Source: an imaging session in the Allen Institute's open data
# Under a still picture, inhibitory cells in visual cortex keep climbing

A picture that never moves might be expected to fade from the visual cortex. In this mouse, the inhibitory cells did the opposite. The longer a pattern of stripes stayed on the screen, the more active they became, for nearly half a minute, and only partly because the mouse ran more. Their preferences among the patterns also grew stronger over the first ten seconds or so. When the pattern was replaced, the cells gave one brief burst, fell to their lowest level and started again. For at least twenty seconds afterwards they carried a faint negative of the picture that had gone.

This slow cycle is visible because the mouse was at an early stage of its training, when pictures stay on continuously. Later stages flash them for a quarter of a second.

## The cells and the task

Inhibitory neurons release GABA and control when, and how strongly, the excitatory cells around them fire. Other work divides them into families. Parvalbumin (PV) cells inhibit cell bodies, somatostatin (SST) cells inhibit dendrites, and VIP cells mainly inhibit other inhibitory cells. Here all families carried the calcium indicator jGCaMP8s, so they were seen together but cannot be told apart.

The recording followed 780 cells for an hour in the primary visual cortex of one adult male mouse. They lay in eight planes from 49 to 369 µm deep, roughly from layer 1 to the top of layer 4, under a patch 400 µm wide. Activity is given as percent change in fluorescence (ΔF/F), and differences as percentage points, with standard errors across events. Cell counts include only statistically reliable effects.

The mouse stood on a wheel facing a static grating, which switched between vertical and horizontal. A lick within about a second of a switch earned water. Licking too early postponed the switch. There were 194 presentations, with a median stay of 15 s and a longest of 63 s. Each orientation came in two versions, one the other turned by 180°, here called twins. Twins presumably differ only in where their light and dark bars fall.

## Most cells climb while nothing changes

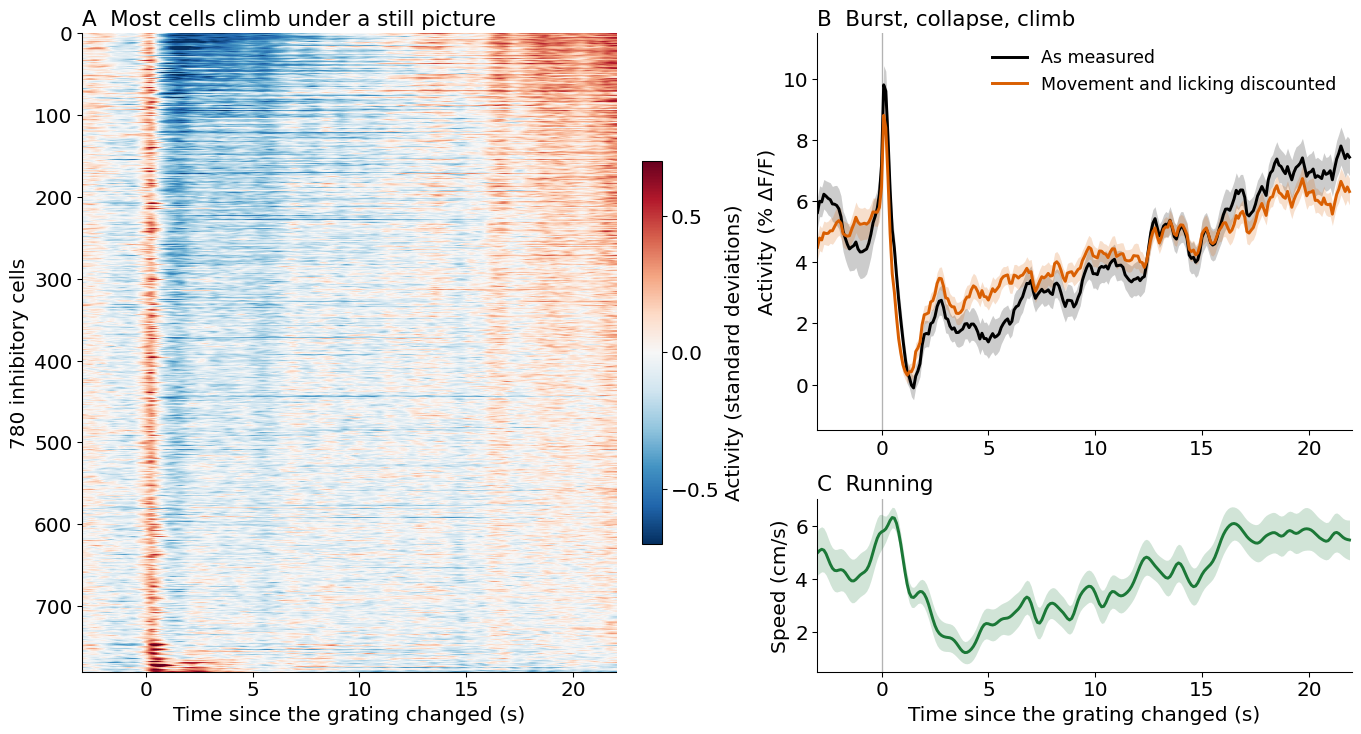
The figure shows the 56 presentations that lasted at least 22 s. Mean activity rose from 2.2% at 3–8 s after the change to 6.9% at 17–22 s. It rose in 53 of the 56. Individually, 652 cells (84%) climbed and only 11 declined, and climbers were the majority at every depth. In the longest presentations the rise levelled off at 25–30 s.

Part of this is running. The mouse slowed to drink and then sped up again (panel C), and these cells follow movement closely. With movement and licking discounted, the rise shrank from 4.6 to 2.8 ± 0.3 points and held in 65% of cells. Crediting the wheel and the licks with everything they could explain left 2.0 points and 42% of cells. The plainest evidence comes from moments when the wheel was still: the cells were 2.8 ± 0.4 points more active in late pauses than in early pauses of the same presentation.

The cells might instead be recovering from the last reward, or anticipating the next. Indeed, 49 of the 56 long presentations followed a reward, and the climb was about twice as steep after rewarded changes as after unrewarded ones. Three observations weigh against reward as the whole story. With movement discounted, the two slopes were alike (0.14 ± 0.02 and 0.12 ± 0.04 points per second). The mouse did not lick more often as it waited. And the climb depended on the picture. Selective cells, with movement discounted, gained 3.8 points under their best grating and only 1.1 under their worst. A general rise in arousal could produce this only by amplifying visual input, which remains possible, since running did so.

Slow growth of this kind is called sensitization. Heintz and colleagues (2022, PMC8873261) found it in PV and VIP cells during 10 s of drifting grating, with time constants of roughly 4 to 8 s, whereas most SST cells weakened. The present cells extend that picture to a motionless stimulus and a longer rise. A plausible mechanism is that the climbers are gradually released by other inhibitory cells, or synapses, that tire. Few cell bodies here declined, however, so the recording does not reveal such a source.

## A change brings a burst and then a collapse

At a change, 72% of cells gave a burst. The population peaked within about 0.15 s, averaged 3.8 ± 0.2 points above its preceding level, and was back down by half a second. All four gratings evoked it, and its size differed reliably among them in only about 3% of cells. The burst mainly reports that something happened, although the pattern across cells already hinted at which grating had arrived. It is probably driven by the volley that a full-screen change sends through the thalamus and the local excitatory cells.

The cells then kept falling. At 1–2 s, 77% of them were below their level before the change, and the population was down by 3.7 ± 0.3 points. The collapse needed neither licking nor stopping. After 32 changes that drew no lick for four seconds, activity still fell by 1.9 ± 0.6 points, although the mouse ran slightly faster on average.

A group of 34 cells escaped the collapse and stayed raised at 1–2 s. Of these, 24 lay at 282 µm or deeper, where only 39% of all cells were, although cells there were also brighter and easier to measure. They are candidates for cells that hold the others down after a change, and SST cells would fit that role, but this is a guess. A simpler contribution is that the cells favouring the old grating lose their drive well before those favouring the new one have built up theirs.

Some of the shared dip may be optical. Gratings can dim even an activity-independent fluorescent protein, through changes in the blood vessels (Yogesh and colleagues, 2025, PMC12119086). That would not readily explain why the cells that fell furthest depended on which grating had just left.

## The cells slowly spell out which grating is present

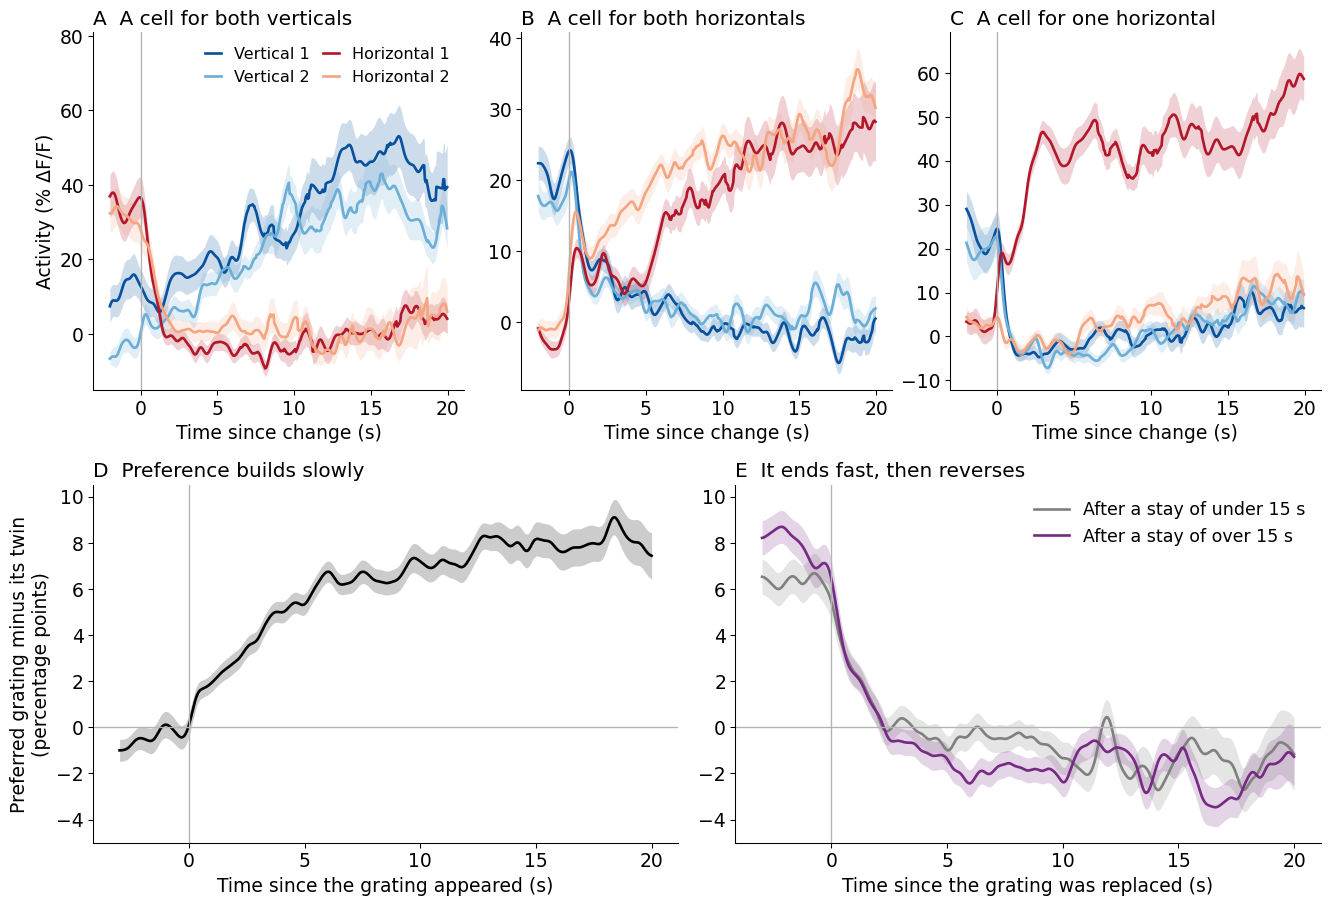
Inhibitory cells are often described as broadly tuned, because they pool input from many excitatory neighbours. Once the burst had passed, these cells were discriminating. From 3 s onward, 43% distinguished vertical from horizontal on average, and a quarter ranked both twins of one orientation above both of the other (panels A and B show strong examples). More surprisingly, 67% distinguished a grating from its twin, after allowing for a trace of screen light that seems to have reached the microscope and mimicked a preference in the dim upper planes. The cell in panel C responded strongly to one horizontal grating and treated the other much as it treated the verticals.

Shared orientation did not make two gratings especially alike to this population. A selective cell's second-best grating was the twin of its best in 28% of cases, about the one in three expected by chance. Most cells leaned towards the same member of each pair, but 65% still separated twins once the signal common to the population was set aside. The pattern across cells identified which of the four gratings was present in 90% of held-out presentations at 1–2 s, and in 96% at 4–5 s.

The preference took seconds to develop (panel D). In strongly selective cells chosen on other presentations, the gap between preferred grating and twin was about 1 point in the first half second. It reached half its final size at about 3 s, four-fifths at about 6 s, and settled at 8 points. When the grating left, the gap halved in only half a second. An indicator that merely smoothed the signal would slow the rise and the fall alike, so the asymmetry points to the cells or their inputs, although a nonlinear calcium signal could exaggerate it.

The likely reason that twins differ is that each cell receives input from a small part of the screen, which one twin covers with a light bar and the other with a dark bar or a reversed edge. Consistent with that, preference varied with position in the cortex, which holds a map of visual space. In the four deepest planes, about half the cells at one side of the patch leaned towards one horizontal twin, against about a quarter in the far half. Sustained inhibition here seems to describe the local layout of light and dark, a detail the task never asks the mouse to report.

## The old grating leaves a negative afterimage

The preference did more than vanish when a grating was replaced. After two to three seconds it reversed (panel E). Cells that had favoured the departed grating were now less active than they were after its twin, even with the same new picture on the screen.

At 4–12 s after the change, the reversed gap was 1.1 ± 0.3 points, about one-seventh of the gap before the change, and it was almost the same with movement discounted. It tended to grow with exposure, from 0.6 ± 0.4 points after stays shorter than 15 s to 1.5 ± 0.4 after longer ones. It was clear after vertical gratings (1.6 ± 0.4) and uncertain after horizontal ones (0.5 ± 0.4). It also lasted. At 12–20 s it still measured 1.9 ± 0.4 points, or 1.1 with movement discounted.

Lingering calcium would leave a positive trace. A negative one suggests adaptation. It could be a retinal afterimage passed up to the cortex, or fatigue in the cortical cells and their synapses, and this session cannot separate the two. Either way, something in the pathway seems to have been adapting during the very seconds in which the inhibitory cells were becoming more active.

## The cells registered changes that the mouse ignored

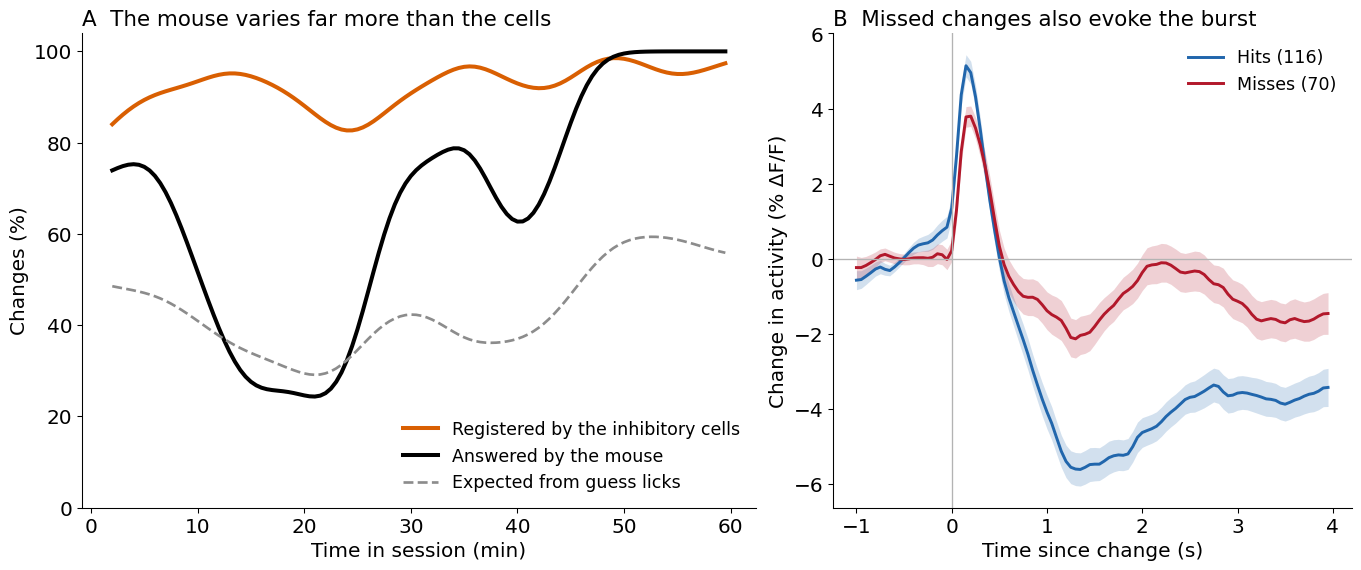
The mouse's performance swung widely. It often licked on speculation, so its hits must be compared with what those guesses would have earned (panel A). In the first nine minutes or so it answered 68% of changes, against about 48% expected from guessing. Until minute 26 it then answered only 29%, no better than guessing. After that it answered 84%, against 47% expected, and it caught every one of the last 46 changes. Because it began above chance, this may be a lapse and recovery of engagement as much as new learning.

The burst hardly followed these swings. It measured 4.0, 3.4 and 4.0 points in the three periods, with no reliable difference between the lapse and the recovery. The pattern across cells in the first third of a second flagged 94% of the changes the mouse answered and 89% of those it missed, at a threshold crossed by 5% of moments without a change. The cells' average alone flagged only about a fifth, probably because movement produces rises just as large.

Activity peaked somewhat higher on hits (panel B), partly because it was already rising before the change, probably when a guess was under way. Measured from just before the change, the burst was 4.0 ± 0.3 points on hits and 3.4 ± 0.3 on misses, a difference within the noise. The clear separation came later. The collapse reached 5.2 points after hits and 1.5 after misses, or 4.7 and 3.1 with movement and licking discounted. That period overlaps drinking, so it may be a consequence of the decision.

Most misses were therefore not failures of the change to reach this circuit. What varied over the hour probably lay in how other areas used the signal, or in the mouse's willingness to act on it.

## The cells rise just before the mouse moves

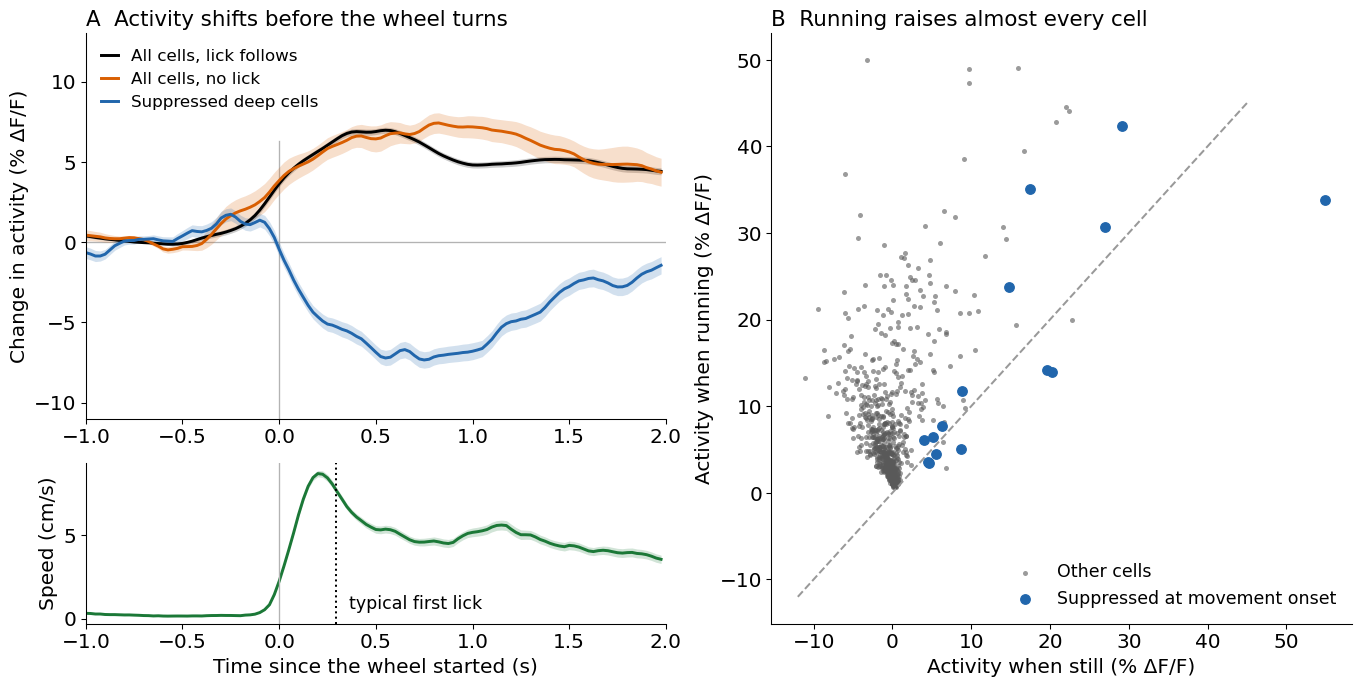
Later in the session the mouse guessed in a rhythm: a pause, a lurch on the wheel and a few licks, about every 3.3 s. Across 550 bouts of guess licking, 69% of cells became more active in the half second before the first lick. That could pass for a signal of the decision to lick, but it belongs mostly to the lurch.

Of 298 starts from stillness, 271 were followed within a second by a lick, typically after 0.3 s. At these starts 95% of cells rose, with the population running 0.1–0.15 s ahead of the wheel (panel A). The rise was 6.1 ± 0.2 points when a lick followed and 5.8 ± 0.6 in the 16 clear cases when none did. Both exceed the burst evoked by changing the whole screen. When the mouse was already moving, no rise preceded the lick. Overall, wheel movement accounted for about four-fifths of the rise before licks.

The short lead suggests an internal signal that accompanies the launch of movement, perhaps from motor areas. Cholinergic axons from the basal forebrain also report locomotion to the visual cortex, but in other work they lagged its onset by about half a second on average (Yogesh and Keller, 2024, PMC11281783), which is too late to explain this rise. A shift of posture or gaze just before the wheel turns could also produce the lead.

## Running lifts nearly every cell, but a few drop when it starts

Sustained running raised 97% of cells and reliably lowered only three (panel B). The median cell gained 5.4 points, and the middle nine-tenths of cells gained between 0.6 and 23. The smallest gains could be optical, since locomotion can brighten even an inert fluorescent protein by about 1% (Yogesh and colleagues, 2025). Running also widened the gap between a selective cell's best and worst gratings, from 6.4 to 9.7 points. It thus both added activity and amplified the visual signal. The broad rise agrees with the finding that PV, SST and VIP cells all increase with locomotion during visual stimulation (Pakan and colleagues, 2016, PMC5030095).

Unlike the burst, this effect grew over the session. At similar speeds, running added 6.3 points in the first 25 minutes and 8.0 afterwards. Greater engagement is one possible cause, but it cannot be separated from the passage of time.

Fifteen cells went the other way at the start of movement, dropping by 5 to 6 points in starts that were not used to pick them. These lay at 237 µm or deeper, but the glow from surrounding inhibitory fibres may hide others. With it subtracted in full, about 50 cells dropped, some as shallow as 140 µm. The fifteen were unusually active during stillness. Like most cells, fourteen of them collapsed after grating changes and eleven climbed under a steady grating, but their collapse was more than twice that of other deep cells. Several were raised by sustained running, so abrupt events seem to suppress them more than locomotion does. They may receive especially strong inhibition from the neighbours that fire at such moments. Small shifts of the brain out of focus could mimic a drop at movement onset, but would not readily explain their matching response to the picture.

## What this adds up to

In this one mouse, the inhibitory population carried three signals at different speeds. A burst lasting under half a second marked each visual change. A widespread rise tracked movement from second to second. A slow build-up reflected which picture was present and how long it had stayed.

The fractions depend on how much of the surrounding glow is assigned to each cell. With that glow subtracted in full, 57% of cells still climbed, 57% collapsed, 60% separated twins and 77% rose with running, while about 5% fell with it. Only 27% kept a reliable burst, so the burst is the signal most shared with the surrounding tissue. Pupil size and eye position were not available, which leaves arousal and gaze as possible contributors to the climb.

One guess about function is that inhibition builds against whatever has been in view for a long time, muting the excitatory response to it, and that the collapse gives a new picture a few seconds of weaker restraint. Excitatory cells were not recorded. If much of the climb belongs to VIP cells, its net effect on them could even be the reverse.

